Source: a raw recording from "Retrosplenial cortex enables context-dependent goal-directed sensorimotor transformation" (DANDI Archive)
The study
Thirsty head-fixed mice learn to lick for water within 1 s of a 3 ms single-whisker deflection, but only during one of two background noises, alternating every 20 trials; licking after a 10 ms tone is always rewarded. It asks how context changes cortical activity flow from sensation to movement.

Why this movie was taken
It is one of many recordings, a control for signals not due to calcium. Awake mouse PB201 (male, P75), left dorsal cortex through cleared skull, widefield; single cells unresolved. Marker GFP (line inferred, no usable genotype): brightness changes reflect blood, movement or stray light. One dF/F panel, black -2.4% to white +4.7%, each pixel's 25th percentile subtracted; no haemodynamic, motion or bleaching correction applied for the clip. Anterior right, lateral up, midline along bottom (may be rotated or mirrored); top right corner is outside the brain and can flicker. Pixels 27.8 µm; picture enlarged 2x. 200 frames, 0.15 s each (15 raw frames averaged), 0-29.85 s. Pink noise (whisker rewarded): 2.9 s deflection, first lick ~3.6 s, water; 13.0 and 21.8 s no-stimulus trials, no lick response. Other movements unlisted.

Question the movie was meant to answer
Does calcium-insensitive fluorescence change around the deflection, licking or no-stimulus trials, and if so where and when?

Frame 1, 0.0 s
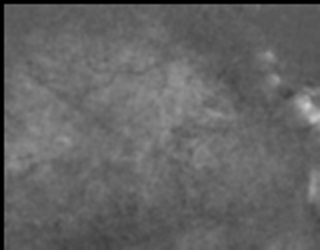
The dorsal cortex of the left hemisphere, seen through cleared skull in an awake mouse, contains whisker, limb, visual, motor and frontal areas beneath a web of surface vessels. In this task, a deflected whisker would normally excite barrel cortex, with activity then reaching motor areas that help drive licking. The GFP here should not report that calcium activity. Its brightness depends instead on how much light the tissue passes: haemoglobin absorbs both excitation and emission, so dilating vessels and rising blood volume dim the cortex, while constriction or washout brightens it. Brain movement shifts vessels and edges across pixels. The coming deflection, licking and no-stimulus trials therefore test how much signal arises without a calcium sensor.

Before any listed trial, the cortex is close to its baseline but not perfectly flat. A broad lateral and posterior-central territory sits perhaps 1% above its own low reference, probably because it holds slightly less blood than at its fuller moments, and a thin, branching vessel stands out darker across it. No area shows a focal response. The strongest signals are compact patches at the anterior margin; their sharp edges suggest displacement or stray light at the border rather than cortical blood flow, though one frame cannot settle this.

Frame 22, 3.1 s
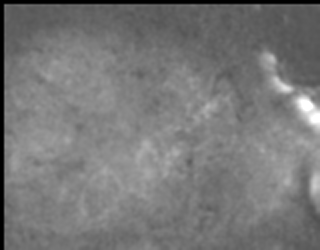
Blood volume probably swings in the lateral arterial tree and the tissue it feeds before the deflection. Its branches darken by 0.9-1.1 s, nearly fade within one 0.15 s frame at 1.5 s, darken again gradually to 2.4 s, and are almost gone at 3.1 s, while nearby cortex dims and recovers with them by about 1%. The dark lines lack paired bright edges, favouring changes in absorbing blood over sideways displacement. A swing of about 1.5 s is long for one heartbeat or breath, but short for vasomotion, which centres near 0.1 Hz [PMC12285523]. Brief changes in arterial pressure could produce it, though nothing here records them.

The whisker deflects at 2.9 s, yet 0.2-0.4 s later barrel cortex shows no distinct focal signal. The broad lateral brightening resembles that at 1.5 s, so it cannot be credited to the stimulus, and functional hyperaemia usually begins later and would dim GFP. What does exceed its earlier range lies at the brain's edges: anterior-margin patches join into a bright band, while the posterior-medial vein brightens by about 1% and retrosplenial and medial frontal cortex by 0.6-0.8%. Paired vessel edges are still absent. The mouse is probably starting to move before its first lick, although stray light remains possible at the margin.

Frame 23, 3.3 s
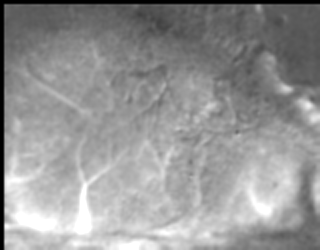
Blood is probably leaving the veins that drain toward the midline, about 0.4 s after the deflection and 0.3 s before the first lick. The posterior-medial vein, faintly brighter one frame ago, now saturates with its branches, most strongly where it widens toward the midline, presumably near the superior sagittal sinus. Most branches have no matching dark edge, which favours loss of absorbing haemoglobin over displacement alone. The brain now seems to shift as well, since lateral and central vessels show adjacent dark and bright lines that were absent when the vein began to brighten.

One cause could explain both: the mouse braces or begins to move, and raised intracranial pressure squeezes its thin-walled veins. In other mice, the large veins beside the sagittal sinus lose haemoglobin early in running, before blood rises in barrel cortex [PMC11931294], and licking or chewing moves the brain [PMC12119086]. No body movement is visible here, and a change in focus could contribute. Functional hyperaemia fits poorly, being slower and expected to dim GFP. Barrel cortex still has no distinct focal response, whereas medial frontal cortex brightens strongly, which could mimic premotor activity in a calcium recording.

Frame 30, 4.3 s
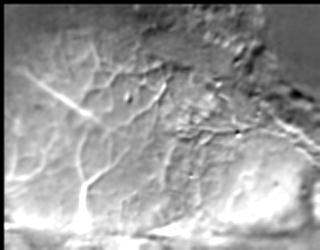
The brain now appears to be displaced as the mouse prepares to lick and then licks, while its veins stay partly emptied. By 3.5 s, just before the first lick near 3.6 s, paired dark and bright edges sharpen along the lateral vessels. A small speck in anterior cortex becomes a dark-bright pair aligned mediolaterally, and the anterior margin flips from bright to dark, which supports displacement there. The pairs strengthen by 3.9 s, ease slightly at 4.1 s and return at 4.2 s, always with the same polarity; that fluctuation could reflect licking or posture, although 0.15 s averaging blurs individual licks.

The medial veins remain bright for a full second, and the long posterior-lateral vein brightens too, mostly without a dark partner. This supports sustained venous compression, though focus change remains possible. Medial frontal cortex dips near 3.6 s, then brightens broadly toward saturation by 4.2-4.3 s, so a calcium sensor could falsely suggest lick-related premotor activity. Lateral cortex does the opposite at first: presumed barrel cortex and its surroundings dim by about 1.3% between 3.3 and 3.8 s, then recover by 4.3 s. The dip is broad and reverses within half a second, so tilt or pressure fits better than hyperaemia, and no distinct barrel focus appears.

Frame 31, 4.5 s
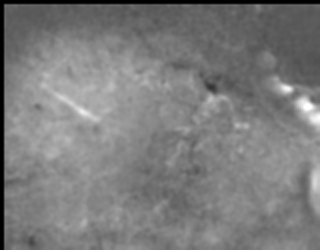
The brain appears to settle back close to its resting position about 0.9 s after the first lick. Within a single 0.15 s frame, the paired dark and bright vessel edges largely vanish, the anterior speck loses its dark partner, and medial frontal cortex falls from near saturation to about 1% above its pre-trial level. The medial veins lose most of their contrast at the same moment, which suggests one mechanical cause, probably a pause in licking or a relaxed posture, though neither is visible.

Veins could refill quickly once pressure drops, but so complete a reset gives more weight to tilt or defocus than my earlier notes on venous emptying allowed. Only part of the posterior-lateral vein stays bright without a clear dark flank, perhaps because it still holds less blood or has not fully realigned.

Barrel cortex shows no focal response. Central-medial cortex is now darker than its surroundings. It was brighter than barrel cortex until 4.2 s, so blood may already be gathering there, but the change is still too weak and diffuse to call hyperaemia. The abrupt loss of the frontal signal further supports a movement artefact.

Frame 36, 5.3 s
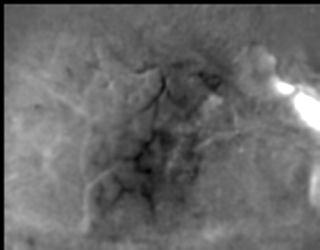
Arterioles over central-medial cortex are now probably dilating and filling the tissue with blood: functional hyperaemia. The faint darkening I left undecided at 4.5 s was probably its beginning. It is still weak at 4.8 s, then deepens steadily through 5.3 s, about 2.4 s after the deflection and 1.7 s after the first lick. A branching vessel tree darkens together with the tissue around it, mostly without bright partners, which favours added haemoglobin over displacement. The delay and steady growth suit neurovascular coupling better than the earlier fast swings.

The territory probably includes limb sensory and adjacent motor cortex, so movement is a likelier driver than the whisker alone. In other mice, running raises blood volume in forelimb and hindlimb cortex but not in frontal cortex [PMC6893036]. Nearly all of the cortex brightens briefly at 4.7 s, lateral and presumed barrel cortex most, to almost 3% and without a focus, then dims diffusely.

The brain also moves again, now to the other side of its resting position: relief-like vessel edges sharpen at 5.0 s with polarity opposite to that during licking. Medial veins are bright again from 4.7 s in spite of this reversal, which favours renewed emptying, though defocus remains possible. In a calcium recording, this hyperaemia could pass for inhibition.

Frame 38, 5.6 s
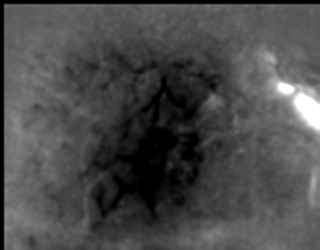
The arterioles over central-medial cortex probably keep dilating, and the hyperaemia reaches its strongest level so far, about 2 s after the first lick. The vessel tree and the tissue between its branches merge into one dark territory, clipped at the -2.4% floor, so its true depth is hidden. Smaller vessels over lateral cortex, including presumed barrel cortex, now darken too, but still without a distinct focus.

The deepening is modest at 5.4 s and abrupt by 5.6 s, when nearly the whole cortex also dims by almost 0.8%. Neurovascular coupling alone probably does not explain that step. The brain appears to settle at the same moment: relief-like edges, still opposite in polarity to those of licking, sharpen at 5.4 s, then soften, and the bright medial veins fade. Released pressure could let blood return everywhere, adding to local dilation, though refocusing or a pulse could contribute. With less displacement, the lateral trunk's branches look dark on both sides of its fork, supporting blood absorption. The anterior margin stays saturated while the vessel edges fade, so it probably reflects stray light or local movement rather than the position of the whole brain.

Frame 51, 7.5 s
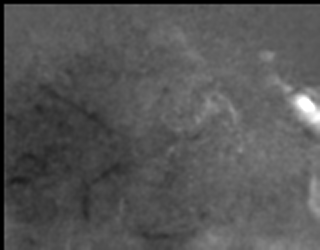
Functional hyperaemia peaks and then clears: central arterioles probably dilate fully, then constrict back as blood drains downstream. The dark central-medial territory spreads posteriorly and laterally, becoming broadest around 6.2 s, about 3.3 s after the deflection and 2.6 s after the first lick. Presumed barrel cortex is inside the diffuse lateral part and falls to -1.6%, but without its own focus; frontal cortex dims less, to about -0.5% laterally and -1.1% medially. This smooth growth with few relief-like edges makes neurovascular coupling a large part of the dimming.

Recovery takes about a second. The dark branches of the lateral arterial fork blur by 6.6 s while the tissue is still dim; lateral cortex then clears mostly by 6.9 s and the medial core by about 7.4 s, leaving mild posterior dimming at 7.5 s. As the tissue clears, a branched posterior-medial vessel, from about 7.0 s, and the long posterior-lateral vein emerge dark, though they were bright during licking. This artery-to-tissue-to-vein order suggests venous refilling or drainage, though refocusing could contribute. The anterior margin shrinks too.

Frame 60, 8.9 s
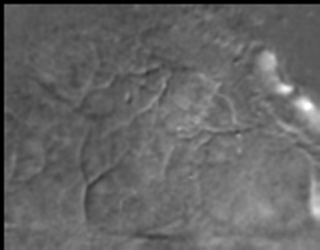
The mouse probably moves again near 8.9 s, shifting the brain about 6 s after the deflection, with no listed task event. Until 8.7 s, blood lingers in posterior cortex and its draining veins: the dimming persists and deepens slightly by 8.1 s, reaching toward central and medial frontal cortex, and the posterior veins stay dark. Meanwhile a curved vessel in anterior cortex brightens gradually, mostly without a dark partner. It could be an arteriole constricting after hyperaemia, though slow drift or defocus could also expose it.

By 8.9 s, within about 0.2 s, paired dark and bright edges outline vessels across the cortex, new patches appear along the anterior margin, and the posterior dimming largely disappears. That is too abrupt for vasoconstriction. Unlike at 3.3 s, the posterior-medial vein shows adjacent opposite edges, favouring displacement over emptying, although altered pressure or focus may brighten the tissue. Medial frontal cortex also brightens by about 1%, so such a signal needs no whisker stimulus.

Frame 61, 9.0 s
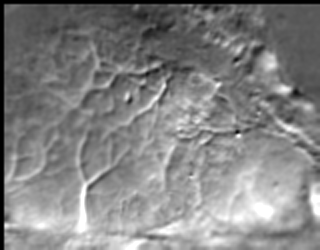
The mouse probably makes a stronger, bracing-like movement that squeezes blood from its medial veins while the brain shifts further. Between 8.9 and 9.0 s, the posterior-medial vein's trunk changes from a thin dark-bright edge to a solid bright stripe, widening toward the midline. The strip along the presumed sagittal sinus and a branched vessel in medial frontal cortex brighten too. With no dark partner along the trunk, emptying now looks more likely there than my 8.9 s note allowed, though defocus could do the same. Displacement also grows: the anterior speck becomes a sharp dark-bright pair, and relief-like edges strengthen along lateral vessels, with the same polarity as during licking.

Shift and medial brightening rose together over these two frames, whereas before the first lick the vein began to brighten a frame before any vessel edges. The order therefore does not show which causes the other. Medial frontal cortex saturates near the midline, closely repeating the pattern around licking, but without a listed stimulus or lick. This pattern therefore seems to follow movement, not sensation or reward. Presumed barrel cortex shows vessel edges and a mild, unfocused brightening.

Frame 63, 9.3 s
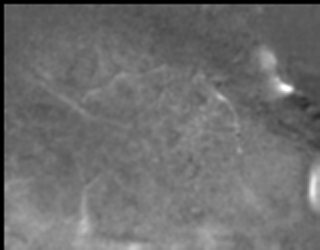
The mouse probably relaxes after a brief movement, letting the brain return close to its resting position while its veins refill more slowly. At 9.2 s the whole pattern persists as a weaker copy: vessel edges, the anterior speck's pair and medial frontal brightening all fade in place. That suits either a smaller shift or a return partway through the averaged frame. By 9.3 s nearly all the edges are gone, about 0.4 s after they appeared, but frontal cortex is still about 1% brighter than at 8.7 s. With so little displacement, that remainder may be low blood volume or altered light. A brief passage through the resting position, rather than relaxation, would look the same.

The posterior-medial trunk stays faintly bright, and the long posterior-lateral vein, dark until 8.7 s, now appears bright with no clear dark partner. A similar remnant followed licking at 4.5 s, favouring veins still short of blood, though residual defocus remains possible. The curved anterior vessel also reappears, consistent with the slower change before this movement. Barrel cortex has no focal response, and no new hyperaemia is evident yet.

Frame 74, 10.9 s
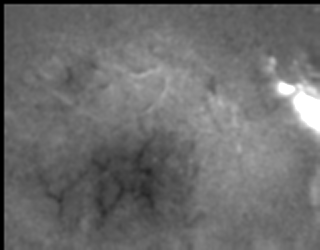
Arterioles over central-medial cortex probably dilate again, producing a second functional hyperaemia after movement with no listed stimulus. The quiet frame at 9.3 s was a crossing rather than a rest: by 9.5 s relief-like edges return with opposite polarity, briefly reverse and nearly vanish at 9.8 s, then stay reversed to 10.5 s, so the brain swings to both sides of its resting position. The medial veins remain bright through both polarities, favouring emptying over displacement. Lateral cortex, including presumed barrel cortex, and tongue-jaw motor cortex brighten broadly by 10.2 s, above 2%, more than medial frontal cortex does; none of this follows a stimulus.

Central cortex is already slightly darker than its surroundings at 10.2-10.4 s. By 10.7 s a branching tree and nearby tissue darken strongly, about 1.8 s after movement began at 8.9 s, resembling the delay after licking. This supports movement, rather than whisker input or reward, as the driver, although the brain settles simultaneously, so returning blood or refocusing may sharpen the onset.

The posterior-medial vein is still faintly bright beside the dark tree at 10.7 s and fades by 10.9 s, consistent with tissue filling before veins. A small posterior-lateral patch also darkens, too weak to assign to barrel cortex. The anterior margin stays saturated after the vessel edges fade.

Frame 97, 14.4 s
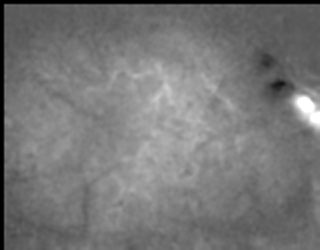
The second functional hyperaemia spreads and then clears while the mouse stays still. The dark vessel tree blurs into the surrounding tissue by 11.6 s, and by 12.2 s diffuse dimming covers posterior, central and lateral cortex, including presumed barrel cortex. Most clears by 12.6 s, exposing the posterior-medial vein as a dark fork, the same tissue-to-vein order as after licking.

The no-stimulus trial at 13.0 s evokes no focal response or relief-like vessel edges. Tissue is slightly darker again at 13.2 s, then brightens gradually, most in central and lateral cortex. The last 0.5% of that rise comes within one 0.15 s frame at 14.4 s, as at 1.5 s. Clearing began before the trial, so the trial need not have caused either part.

Branching lateral vessels now shine without dark partners while the vein stays dark, which suits low arterial blood volume better than displacement or defocus. Arterioles probably constrict during the slow part; in other work, constriction often follows dilation, although spontaneous vasomotion or falling arousal could also lower blood volume. The final step is too fast for arteriolar muscle, so a sudden drop in arterial pressure, perhaps from heartbeat or breathing, probably adds to it.

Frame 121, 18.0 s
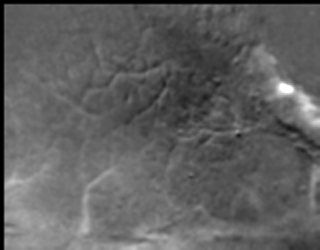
The lateral arterial tree probably loses blood once more in a sudden pressure swing, then a new movement shifts the brain and empties its medial veins. From 14.4 to 16.8 s the broad brightening shrinks toward central-medial cortex as blood volume recovers elsewhere, and the dark posterior-medial vein blends into its surroundings. At 17.0 s the trunk, fork and much of the cortex brighten again within one 0.15 s frame, by about 0.6%, and fade over the next half second. The faint brightness that remains in the fork and the curved anterior vessel could be mild constriction, but the abrupt part is not.

By 18.0 s, within 0.6 s and 5 s after the no-stimulus trial, dark-bright edges outline lateral and anterior vessels, with polarity opposite to that during licking, and the anterior margin reorganises. Both posterior veins and the strip near the midline turn bright, mostly without dark partners, so venous compression again seems likely, though defocus could contribute.

Anterior-lateral cortex darkens too abruptly for hyperaemia alone; tilt or altered light is likelier. Medial frontal cortex is slightly dim rather than saturated, so frontal brightening may depend on the direction in which the brain moves, not on movement alone.

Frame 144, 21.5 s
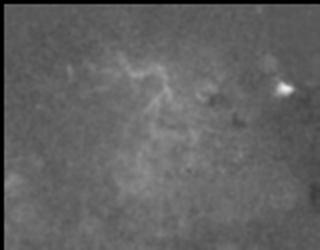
Arterioles over central-medial cortex probably dilate a third time, producing a more confined and shorter functional hyperaemia after the movement near 18 s. As vessel edges and bright medial veins fade at 18.6 s, a dark focus appears there, about 1 s after the movement began, and is deepest at 18.8-19.1 s. By 19.2 s it is a small branching tree with darkened tissue around it. It then blurs and nearly clears by 20.3 s. At its centre the loss of brightness rivals the second episode, but it covers only about a quarter of the area. The same territory has now responded three times, twice without a listed stimulus or lick, which strengthens movement as the driver. The anterior-lateral darkening fades with the edges, supporting tilt or altered light.

Lateral arterioles probably constrict meanwhile: their fork, near presumed barrel cortex, brightens gradually to a maximum at 20.1-20.3 s without dark partners, then fades. Blood lost from around an active area occurs in other work, though vasomotion could also explain it. Central tissue turns faintly bright by 21.5 s, perhaps a post-dilation undershoot, so the coming no-stimulus trial starts from an unsettled vascular baseline.

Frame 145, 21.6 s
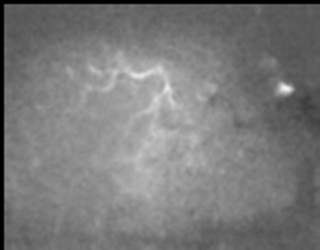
The lateral arterial tree probably loses blood in a rapid pressure swing, just before the 21.8 s no-stimulus trial. Within one 0.15 s frame, its trunk, fork and fine posterior and central branches turn sharply bright, and most of the cortex between and around them brightens too, by about 0.9%. The branches stay in place without dark partners, and the anterior bright patch barely changes, so displacement is unlikely. The medial veins do not stand out, unlike during movement, which argues against venous squeezing. The same pattern rose just as suddenly at 1.5, 14.4 and 17.0 s, more weakly, so this is a recurring event of the quiet cortex.

It is too fast for arteriolar muscle alone to constrict. A low point in the arterial pulse, perhaps a delayed heartbeat or breathing, fits better, adding to blood volume that was already low; averaging should blunt regular heartbeats, and a flicker in illumination would not outline arteries this way. Since the change precedes the trial and presumed barrel cortex has no separate focus, it is not stimulus-related.

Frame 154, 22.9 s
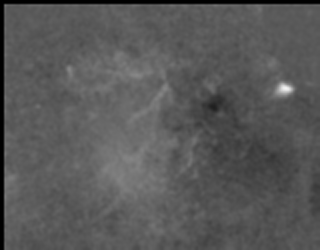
Blood probably refills the lateral arterial tree after the pressure swing, while anterior arterioles dilate in a new territory. The bright trunk and fine branches fade over about 0.6 s, with the surrounding tissue. This return is slower than the one-frame onset, so a brief pressure drop restored over several heartbeats now fits better than the single delayed beat I suggested at 21.6 s.

Anterior-central cortex does not stop at its earlier level. A small dark focus was already present before the trial, at about two-thirds of its later contrast from 21.2 s; it holds until about 22.4 s and then deepens to 22.9 s. The diffuse tissue darkening around it, toward medial frontal and tongue-jaw motor cortex, appears mostly as the swing ends, by 22.2 s, and persists. Its persistence, without bright medial veins or widespread paired edges, favours local blood filling over displacement, although a bright patch beside the focus means slight tilt remains possible. Posterior-central tissue stays brighter, and the fork's posterior branch brightens again, so blood volume is diverging regionally.

The focus predates the 21.8 s no-stimulus trial, so the trial did not start it; the wider darkening follows the trial in time, but also follows the pressure swing. Vasomotion or an unseen small movement are likelier than a trial response.

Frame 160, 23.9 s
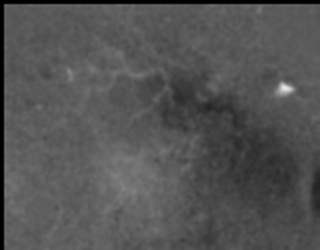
Blood probably fills anterior-central and medial frontal cortex to a peak at about 23.4-23.6 s, then partly leaves. The dark focus deepens and joins two broad dark areas, one beside the lateral arterial fork and one in medial frontal cortex, largely spared after licking. The medial veins do not brighten and paired edges do not spread, so dilation in a different territory remains likelier than whole-brain displacement. However, faint stripes flicker near the anterior margin and a dark patch grows at its medial end, so slight tilt or local movement may contribute.

A faster pressure swing probably rides on this change: much of the cortex dims by 23.4 s, then brightens within one frame at 23.9 s as the fork's fine branches sharpen. The frontal dimming survives both steps, and the former focus now resembles a curved dark vessel. Posterior-central tissue stays brighter throughout. The peak comes about 1.7 s after the no-stimulus trial, but its earlier start argues against a trial response; a calcium recording could mistake it for frontal suppression.

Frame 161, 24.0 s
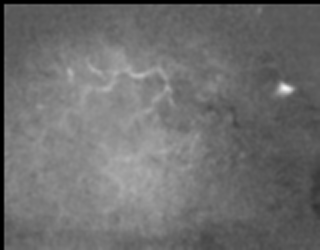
The lateral arterial tree probably loses blood in another rapid pressure swing, continuing the brightening that began at 23.9 s. Within one 0.15 s frame its trunk, fork and posterior branches turn sharply bright, finer central branches emerge, and cortex brightens around them by about 1%. The vessels stay in place without dark partners, the anterior bright patch barely changes and the medial veins do not stand out, as at 21.6 s. Far-lateral tissue and the strip along the midline brighten little or not at all, which argues against a flicker in illumination. It is the fifth such step, after 1.5, 14.4, 17.0 and 21.6 s; two neighbouring pairs lie about 2.5 s apart, which suits an irregular heartbeat or breathing, though neither is recorded.

Anterior-central and frontal cortex rise in the same step, but from a lower start, so they remain about 0.9% darker than the cortex as a whole, almost as much as before it. The frontal darkening is therefore largely separate from these swings. The curved anterior vessel also stays dark, consistent with lasting dilation there. Presumed barrel cortex has no separate focus.

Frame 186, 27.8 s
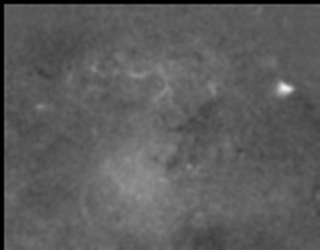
Anterior-central and medial frontal cortex probably drain, then fill with blood a second time. By 25.2-25.8 s the earlier darkening and its curved vessel have faded, tissue around the lateral arterial fork brightens, and a thin branched vessel in central cortex turns dark. That could be a vein carrying blood away, as after the earlier hyperaemias, or an arteriole already dilating.

Over the next 0.8 s nearly all of the cortex dims, to 26.6 s, most deeply in a band from beside the fork into medial frontal cortex. The fork and surrounding cortex then brighten within one 0.15 s frame at 27.0 s, by about 0.6%, and fade by 27.5 s, while a milder anterior-central dimming persists. The sudden widespread step repeats the earlier pressure swings; the gradual and lasting part suits local dilation, probably vasomotion. The unchanged anterior bright patch and lack of bright medial veins or widespread paired edges argue against movement, making the small movement I suggested at 22.9 s less likely.

Posterior-central tissue stays relatively bright and presumed barrel cortex has no focus. This second filling comes almost 5 s after the no-stimulus trial, so a trial response is unlikely.

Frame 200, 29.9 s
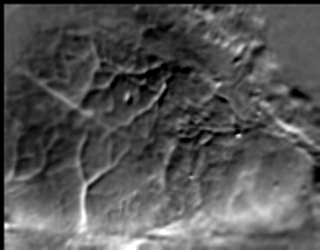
The mouse probably makes another movement with no listed task event, shifting the brain and squeezing its veins. First, at 27.9 s, the lateral arterial fork and most of the cortex brighten by 0.8% within one frame, another sudden pressure swing, and fade by 28.7 s. At 28.8 s the fork sharpens without clear dark partners and the posterior-medial vein begins to brighten, before paired edges outline vessels everywhere at 29.1 s. They soften at 29.6 s, then reverse polarity at 29.7 s and strengthen by 29.9 s, so the brain has probably swung to the other side of its resting position, the side it took during licking. Both posterior veins stay bright through this reversal, which favours emptying over displacement, though defocus remains possible.

Tissue in front of the fork darkens deeply by 29.4 s and largely lifts by 29.9 s, too fast for hyperaemia alone; tilt, pressure or altered light is likelier. Presumed barrel cortex falls more mildly, to about -0.9%, and stays dim. Medial frontal cortex brightens again only after the reversal, without a listed stimulus or lick, which fits a signal set by the direction of displacement. Overall, the largest GFP changes accompany apparent movement and the blood-volume changes that follow, and presumed barrel cortex never shows a distinct whisker response.

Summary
Cortical blood vessels and brain movement probably drive this GFP signal, because haemoglobin absorbs excitation and emission light and displacement moves vessels across pixels. Around the deflection and licking (3.1-4.3 s), the medial veins brightened, probably squeezed as the mouse braced, while vessels gained paired edges, medial frontal cortex brightened and lateral cortex dipped briefly. The brain settled at 4.5 s, then shifted the opposite way near 5 s. Arterioles over central-medial cortex probably dilated, darkening the tissue from 4.8 s, most broadly near 6.2 s, and largely clearing by 7.5 s as veins darkened.

Apparent movements without listed events, from 8.9 s and near 18 s, were followed by similar dimming at 10.7-12.2 s and, over a smaller area, at 18.6-19.5 s. During quieter periods, the lateral arteries and most of the cortex brightened within single frames at 1.5, 14.4, 17.0, 21.6, 24.0, 27.0 and 27.9 s, suggesting sudden drops in arterial blood volume. Anterior-central and frontal cortex dimmed at 22.2-23.9 s and again near 26.6 s, probably through vasomotion. Another movement closed the movie (28.8-29.9 s).

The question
Partly answered: calcium-insensitive fluorescence does change, often beyond the display limits. Presumed barrel cortex shows no focus after the 2.9 s deflection, whereas a GCaMP6f mouse from this dataset shows a focal rise of about 0.8% there within 0.3 s. Medial vein and frontal changes begin faintly at 3.1 s and strongly at 3.3 s, before the first lick, and continue to 4.3 s; central-medial dimming follows (4.8-7.4 s). Another recording of this mouse shows the same medial brightening after a rewarded deflection.

The 13.0 s no-stimulus trial brings no immediate focal response, with broad brightening by 14.4 s. Around 21.8 s, arterial brightening (21.6 s) and the anterior focus precede the trial; wider frontal dimming follows both. Similar medial and frontal changes at 8.9-9.3 and 29.7-29.9 s lack listed events. With one deflection, unrecorded movement, no correction and clipped display, small evoked signals and causes remain unresolved.

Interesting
1. Central-medial dimming followed apparent movement three times (5.3, 10.7 and 18.9 s), after about 1-2 s. It could be limb or motor hyperaemia; in other mice, running raises blood volume in limb cortex but not frontal cortex [PMC6893036]. I am fairly confident of added blood, less of its neural cause. Body video, two-wavelength reflectance and interleaved calcium imaging could test this.

2. Medial veins brightened during apparent movement whichever way the vessel edges pointed, whereas medial frontal cortex brightened strongly with only one edge polarity (3.3-4.3, 8.9-9.2, 29.7-29.9 s). Bracing may empty the veins while displacement or tilt makes the frontal signal; in other mice, large draining veins lose blood early in running [PMC11931294]. Confidence is moderate, because defocus could contribute. Abdominal electromyography, intracranial pressure and two-photon measurement of vein diameter, with focus tracking, would separate these.

3. The lateral arterial tree and cortex brightened within one frame seven times, in nearly the same pattern each time and with little displacement. An irregular heartbeat or breath might briefly lower arterial blood volume. I am confident that the brightening recurs, but unsure why. Electrocardiography and respiration, aligned to unaveraged raw frames, could test whether pauses precede each step.

